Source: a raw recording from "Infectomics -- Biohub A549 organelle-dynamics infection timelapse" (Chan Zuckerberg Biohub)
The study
The archive films live human A549 lung adenocarcinoma cells carrying fluorescent organelle reporters on Mantis, a combined label-free and light-sheet microscope, with or without flavivirus. With this marker there are 45 fields of Zika virus at MOI 5 (five wells) and 9 uninfected fields (one well).

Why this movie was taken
It is one field of a systematic collection, not chosen for its content; this one is Zika virus, MOI 5, well B2. Left: fluorescence, green = SEC61B (endoplasmic reticulum), magenta = pAL17 (viral infection reporter). The record does not explain pAL17; from general knowledge, such flavivirus sensors are anchored in the ER and move to the nucleus once cut by the viral protease. Right: label-free phase, same field, one plane. 57 frames, 30 min apart, 5 to 33 h after infection (taking the archive's 'hours post perturbation' as the first frame); 0.260 µm per pixel. Nine frames are empty and shown black. Fluorescence is a projection that may not span the cells' depth, at gamma 0.7 and fixed contrast; bright parts can saturate. Bleaching, drift and focus are uncorrected.

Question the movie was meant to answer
How, if at all, do the ER, the reporter's distribution and the cells' shape and number change over this period after Zika virus is added?

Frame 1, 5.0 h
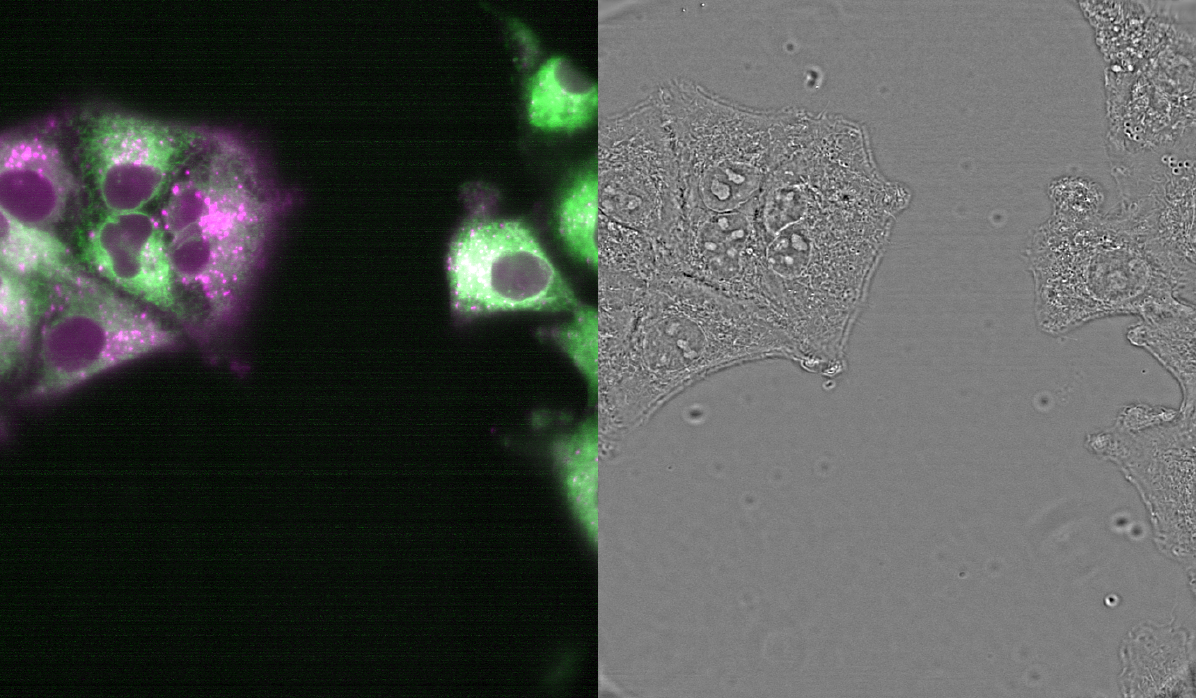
These are A549 lung epithelial cells growing as flat islands, and the ER is the organelle to watch. SEC61B sits in the membrane of the protein-translocating channel, so it marks the sheets, tubules and nuclear envelope where secretory and membrane proteins are made. Flaviviruses depend on this membrane: from other work, Zika translates its polyprotein at the ER, cuts it partly with its NS2B-3 protease, and remodels the membrane into replication compartments. If pAL17 is a sensor of the usual design, that protease would free it to enter the nucleus.

At 5 h the cells look healthy. They are spread and adherent, with ruffling protrusions at free edges, intact nuclei and clear nucleoli in phase. SEC61B fills the cytoplasm around dark nuclei and outlines several nuclear envelopes, with no obvious collapse or large ER mass. Its level varies widely between cells, as does pAL17, so each cell must be compared with itself. pAL17 is mostly cytoplasmic, with bright puncta clustered near nuclei, possibly lysosomes or aggregates. Nuclei carry only a weaker, even signal, which could be uncut reporter, leak or out-of-focus light. No cell shows clear nuclear accumulation, which fits early infection but cannot tell infected from uninfected cells.

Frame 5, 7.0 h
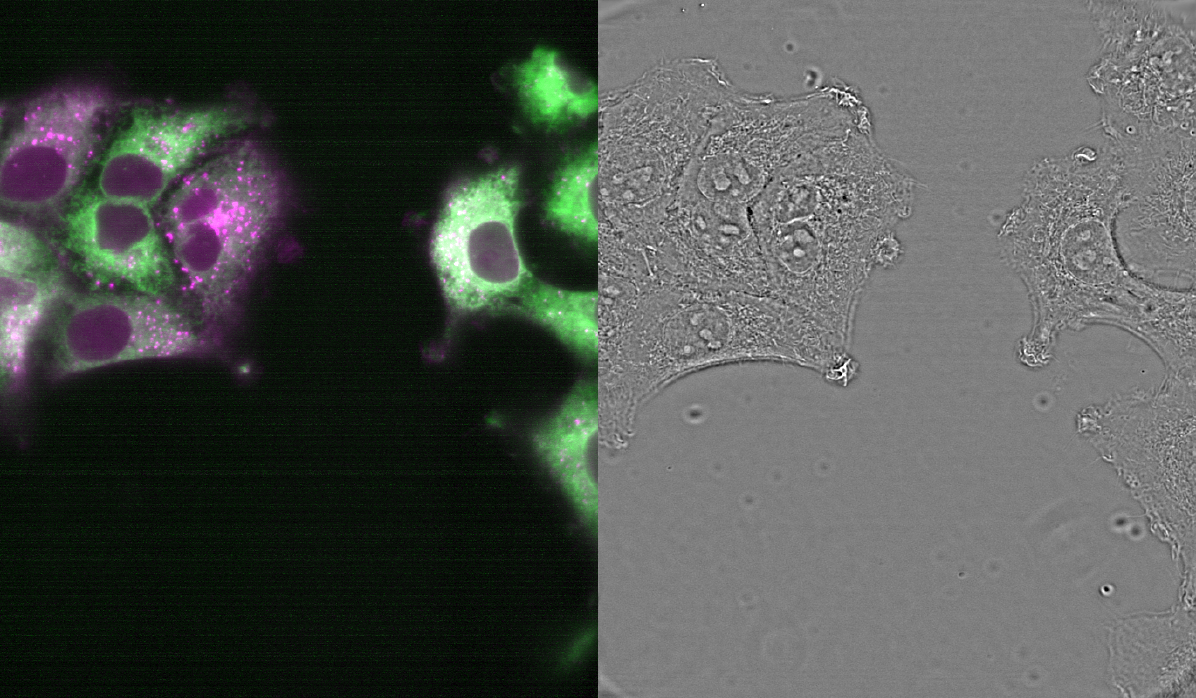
The cells spend these two hours on ordinary epithelial motility, with no clear sign of viral damage. They keep pushing out and withdrawing ruffles and blunt protrusions at free edges within single 30 min steps, probably through actin turnover. The cell facing the gap loses most of its upper protrusion while extending one from its opposite corner, and stays attached to a neighbour. Its ER spreads with the changing cell body but remains a continuous network around the nucleus. In the island, one notched nucleus becomes rounder, which could be mechanical relaxation or rotation. I see no division or death.

pAL17 shows no clear shift into nuclei; its puncta move but persist, still clustered beside the paired nuclei. Ruffles contain pAL17 but little SEC61B, so part of the reporter may be cytosolic or at the plasma membrane rather than held in the ER. That weakens the simple ER-anchored model and offers another source for the faint nuclear signal. Viral protease may still be too scarce to detect, or these cells may be uninfected.

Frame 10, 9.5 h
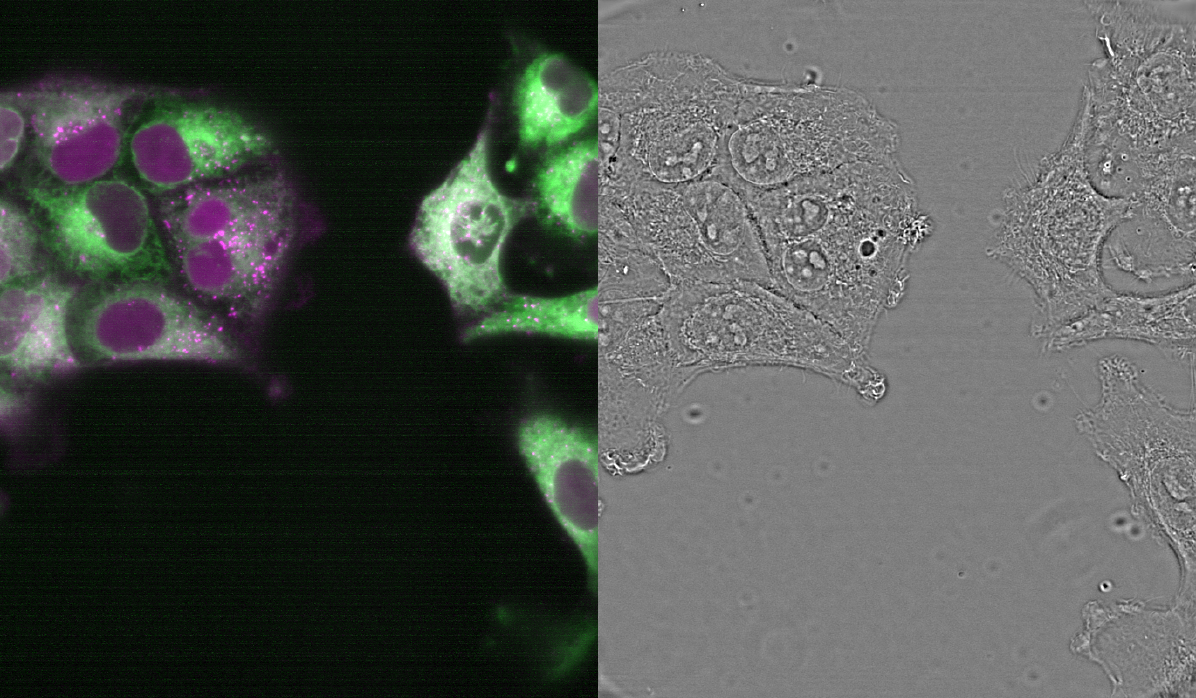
Several island cells begin to show more pAL17 in their nuclei, most clearly the cell with paired nuclei, where nucleus-to-cytoplasm contrast rises and the perinuclear cluster of puncta breaks up. This could be the first viral cleavage, but the rise is modest, and a change in focal depth could contribute, so it needs to persist.

The gap-facing cell does the opposite. By 9.5 h its nucleus has lost its even pAL17 signal, SEC61B-positive strands lie within its outline, and phase no longer resolves its nucleoli. Nuclear envelope breakdown at mitotic entry would explain this, and the angular, tapering cell body may be early retraction. ER above or below the nucleus, or a folded envelope, could look similar.

Ruffling continues. The cell behind it ruffles violently at 8 h and is flat again by 8.5 h. At the island edge, a round vacuole that excludes the reporters appears behind a ruffle, probably a macropinosome. I see no death.

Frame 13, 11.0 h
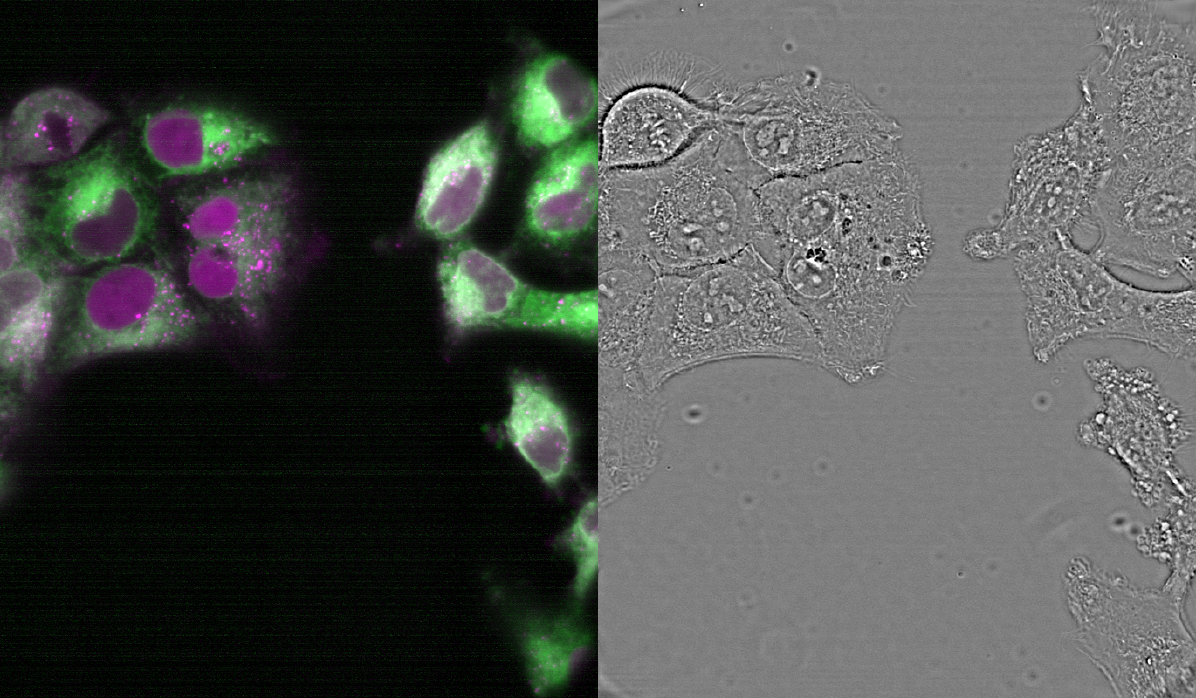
The gap-facing cell completes mitosis, confirming that its nuclear change at 9.5 h was envelope breakdown. By 10.0 h it is two round daughters joined by a thin bridge. By 10.5 h both have SEC61B-outlined nuclei and are respreading, so ER membrane has enclosed the chromosomes again. pAL17 is back in these nuclei but stays weak, probably an uncut baseline.

Other cells follow. The lower edge cell rounds up on retraction fibres by 10.5 h, and two smaller, blebby cells lie there at 11.0 h, probably its daughters. In the upper island, a cell that had strong nuclear pAL17 is probably the one now round, its reporter spread through the cytoplasm around a dark central zone, likely chromosomes. This rounding is better explained by mitosis than by viral damage.

Zika, if present, has not stopped division. In the paired nuclei, pAL17 rises from about 0.7 to 1.8 times the cytoplasmic level between 7 and 11 h, while the cytoplasm loses signal, so reporter is moving in rather than coming into focus. Uninfected fields of this dataset stay near 0.4 to 0.6, which favours viral cleavage. The ER also begins to change: in the notched-nucleus cell SEC61B gathers into a dense patch and the nucleus bends into a crescent around it, before much pAL17 has entered. Zika's ER compartments bend nuclei this way [PMC8699624], though one cell cannot show the cause.

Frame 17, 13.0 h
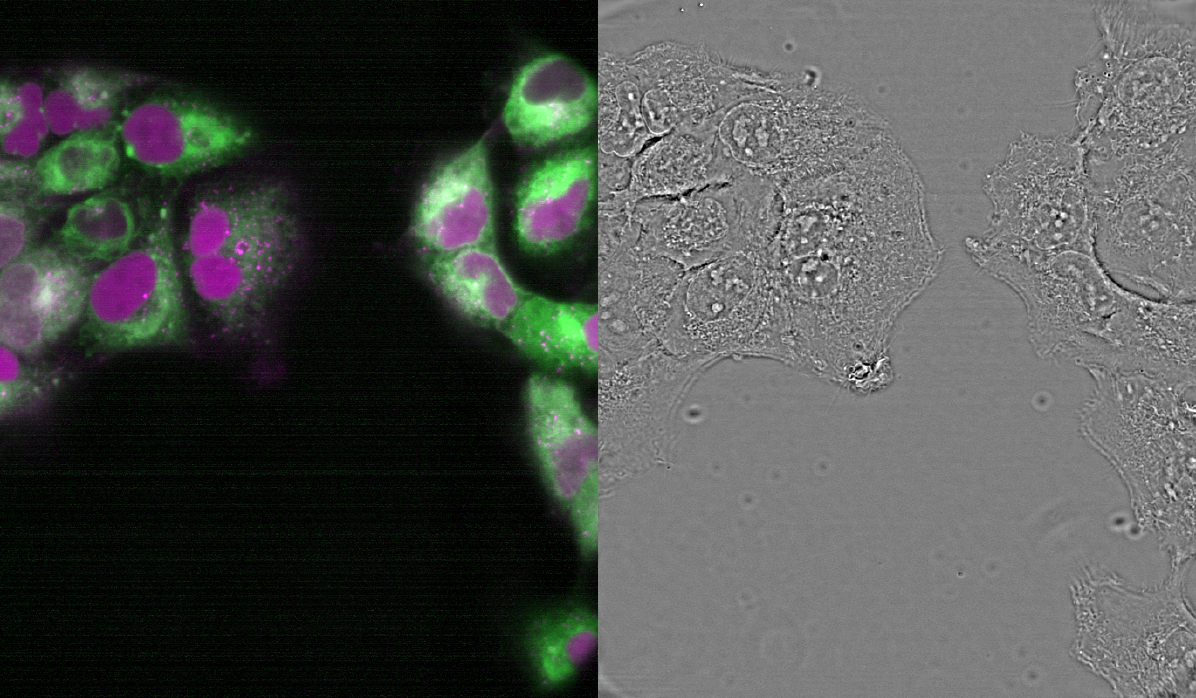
Mitosis sorts out which cells hold pAL17 in the nucleus. The rounded upper-island cell does divide, supporting the earlier reading: two daughters are flattening by 11.5 h, and by 12.0 h their lobed nuclei are again strongly pAL17-positive. The reporter was released at envelope breakdown and returned within about an hour, so much of it must be soluble and imported, as expected of a cleaved sensor carrying a nuclear localisation signal.

The ER-rich cell with the crescent nucleus also divides, so a condensed ER patch does not block mitosis. It rounds up around a chromosome-like plate at 12.5 h, with the SEC61B-dense patch still to one side, and by 13.0 h is two cells, each with SEC61B around a small nucleus. These nuclei are weak in pAL17; the parent's had only just reached its cytoplasmic level at 12 h, and import may be unfinished.

The gap-facing daughters and their non-dividing neighbour gain nuclear pAL17 gradually. Post-mitotic import cannot explain the neighbour, and uninfected cells of this dataset show no such rise although they divide too, so viral cleavage is the likelier cause. In the lower gap-facing daughter the nucleus curves around an SEC61B-rich pocket, perhaps an early ER compartment. The blebby lower-edge cells respread, arguing against viral injury.

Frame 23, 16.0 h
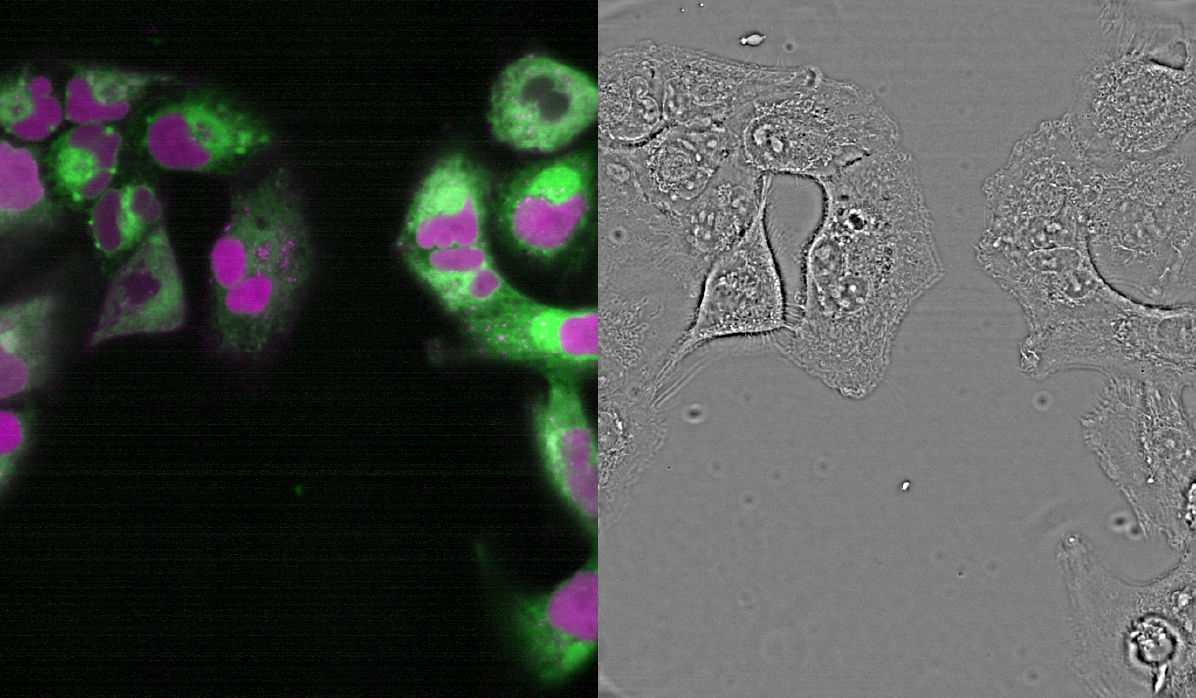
More cells now gather their ER into a dense mass beside the nucleus, so the condensation first seen in the notched-nucleus cell before its mitosis is spreading. In that cell's daughters, SEC61B compacts again from 13.5 h while the nuclei become lobed around it and gain modest pAL17. A gap-facing daughter, its non-dividing neighbour and the upper tapering cell show similar bright masses and indented nuclei, so division alone cannot explain it. In other work, Zika condenses the ER into a juxtanuclear, often ring-shaped compartment that bends the nucleus, in 23% of infected cells at 12 h and 79% at 24 h [PMC8699624], and nuclear pAL17 fits protease activity. Uninfected fields of this dataset show some bean-shaped nuclei but no comparable rise in ER concentration.

Division probably continues. By 16.0 h the island cell beside the paired nuclei contracts into a triangle, its retraction widening the gap between them. Its nuclear pAL17 spreads into the cytoplasm around a dark zone, suggesting envelope breakdown. The top cell across the gap looks similar.

Death also begins. At 15.0 h a cell at the field edge, beside the lower-edge daughter, is a cluster of refractile blebs with SEC61B and some pAL17. A separate round, granular body, rich in pAL17, appears in the open space, probably a detached dying cell. The causes of both are unknown.

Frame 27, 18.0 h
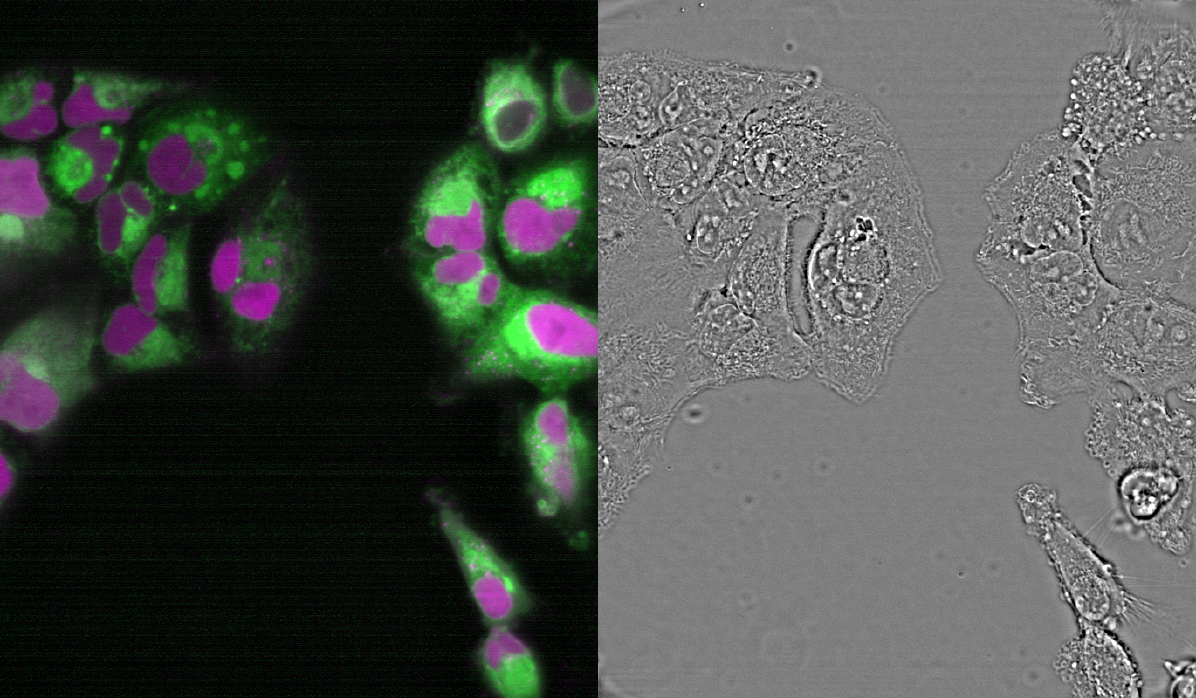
Three more cells divide, so several of these cells still complete mitosis despite the ER remodelling. The triangular island cell and its top counterpart across the gap round up by 16.5 h and are paired daughters by 17.0 h, confirming mitotic entry. The cell lowest on the edge across the gap, not the lower-edge cell that divided at 10.5 h, shows a chromosome plate at 17.0 h and divides by 17.5 h.

Their daughters differ in reporter state. The island and lower-edge daughters reload pAL17 into their nuclei by 18.0 h, as their parents had it, but the top pair's reassembled nuclei stay dark, at about 0.7 of the cytoplasmic level and within the range of uninfected cells, about an hour after division. Mitosis alone therefore does not drive nuclear accumulation; the top lineage is probably uninfected or at an earlier stage of infection, unless import is delayed.

SEC61B-rich patches persist in the rounded lower-edge cell, and one daughter has a dense juxtanuclear mass, suggesting remodelled ER can be inherited. In the upper tapering cell, the mass gives way to scattered SEC61B globules. These could be viral membrane inclusions, but whorls from reporter overexpression or ER-phagy would look similar.

The blebbing cell seen at the field edge at 15.0 h enters view as a round granular body by 17.0 h, tethered beside the upper lower-edge cell. It has not respread, so death is likely.

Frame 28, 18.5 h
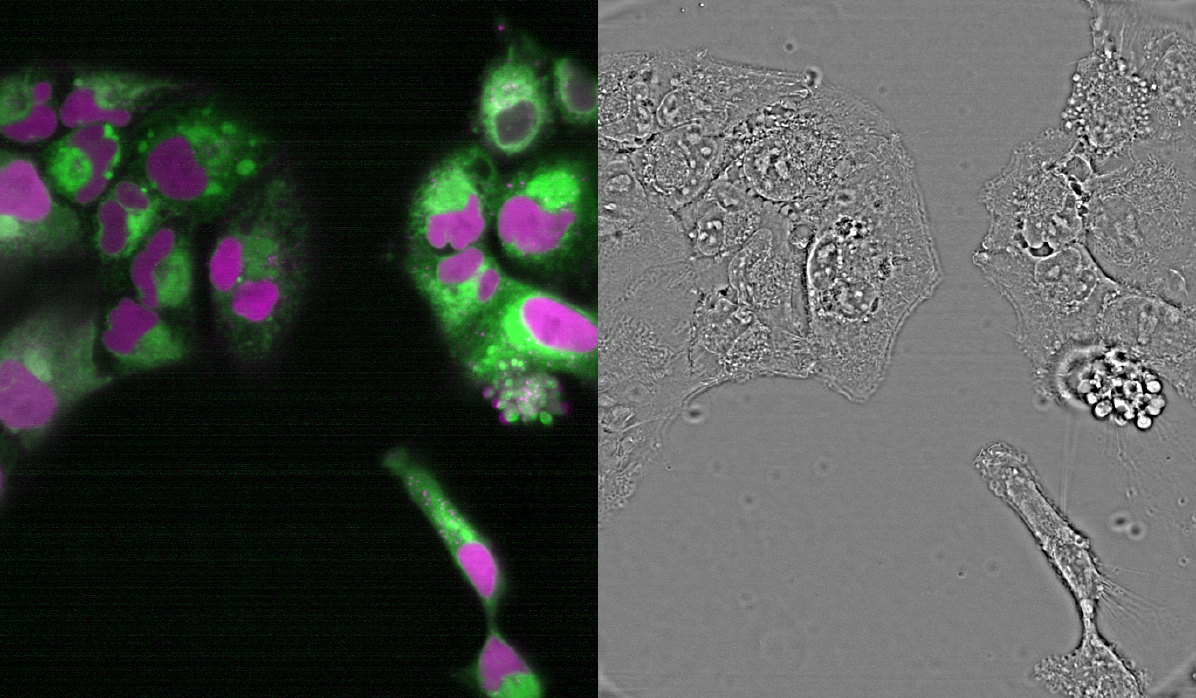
A cell on the right side of the gap, below the neighbour with the large, strongly pAL17-positive nucleus, collapses within 30 min, probably by apoptosis. At 18.0 h it was spread, with two pAL17-positive nuclear profiles; now a compact cluster of blebs abuts that neighbour, leaving thin retraction fibres behind. Caspase-driven actomyosin contraction would produce this. The round body that lay against it at 18.0 h, the cell dying since 15.0 h, seems to have been pulled along, for a round outline lies behind the blebs. Some blebs carry SEC61B and others mainly pAL17, so fragmented ER and cytoplasm are being sorted into separate protrusions. No pAL17-filled nucleus remains, suggesting loss of nuclear integrity. Mitotic blebbing is less likely without a chromosome plate, but the cell's fate must confirm this. Its nuclear pAL17 was weaker than its survivors', so death does not simply track reporter accumulation, and viral cause is unproven.

The lower-edge daughters migrate apart on a thin bridge, and the upper one elongates while its nuclear pAL17 rises. The visible top daughter's nucleus stays dark about 1.5 h after division, making delayed import less likely.

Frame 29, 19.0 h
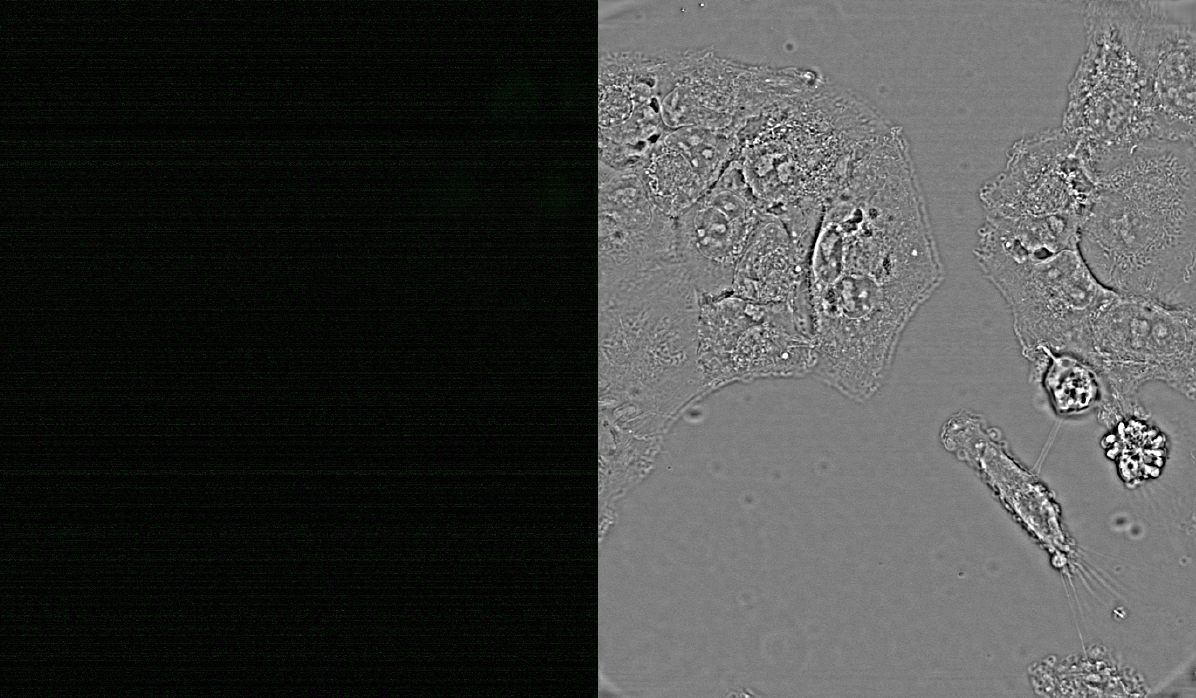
The newly collapsed cell beside the gap is now a tight rosette of blebs, while the rounded granular body just above it, still touching the neighbour, is best read as the older corpse that lay against this cell at 18.0 h. A thin fibre joins that body to the migrating lower-edge daughter, as one did at 18.0 h. One cell has therefore collapsed here, beside one already dying, rather than one cell breaking in two. Division with strong blebbing is not excluded for the rosette, so my apoptosis reading stays provisional until it either respreads or stays shrunken.

The lower-edge daughters lose their broad connection about 1.5 h after division. The upper one pulls in its rear and advances its blunt front, leaving only thin strands toward its sister, so abscission or traction-driven rupture of the bridge is likely. It remains motile despite its earlier nuclear pAL17.

Both reporters vanish from every cell at once while the phase image shows cells still intact, which indicates an acquisition failure. ER and reporter state cannot be judged here.

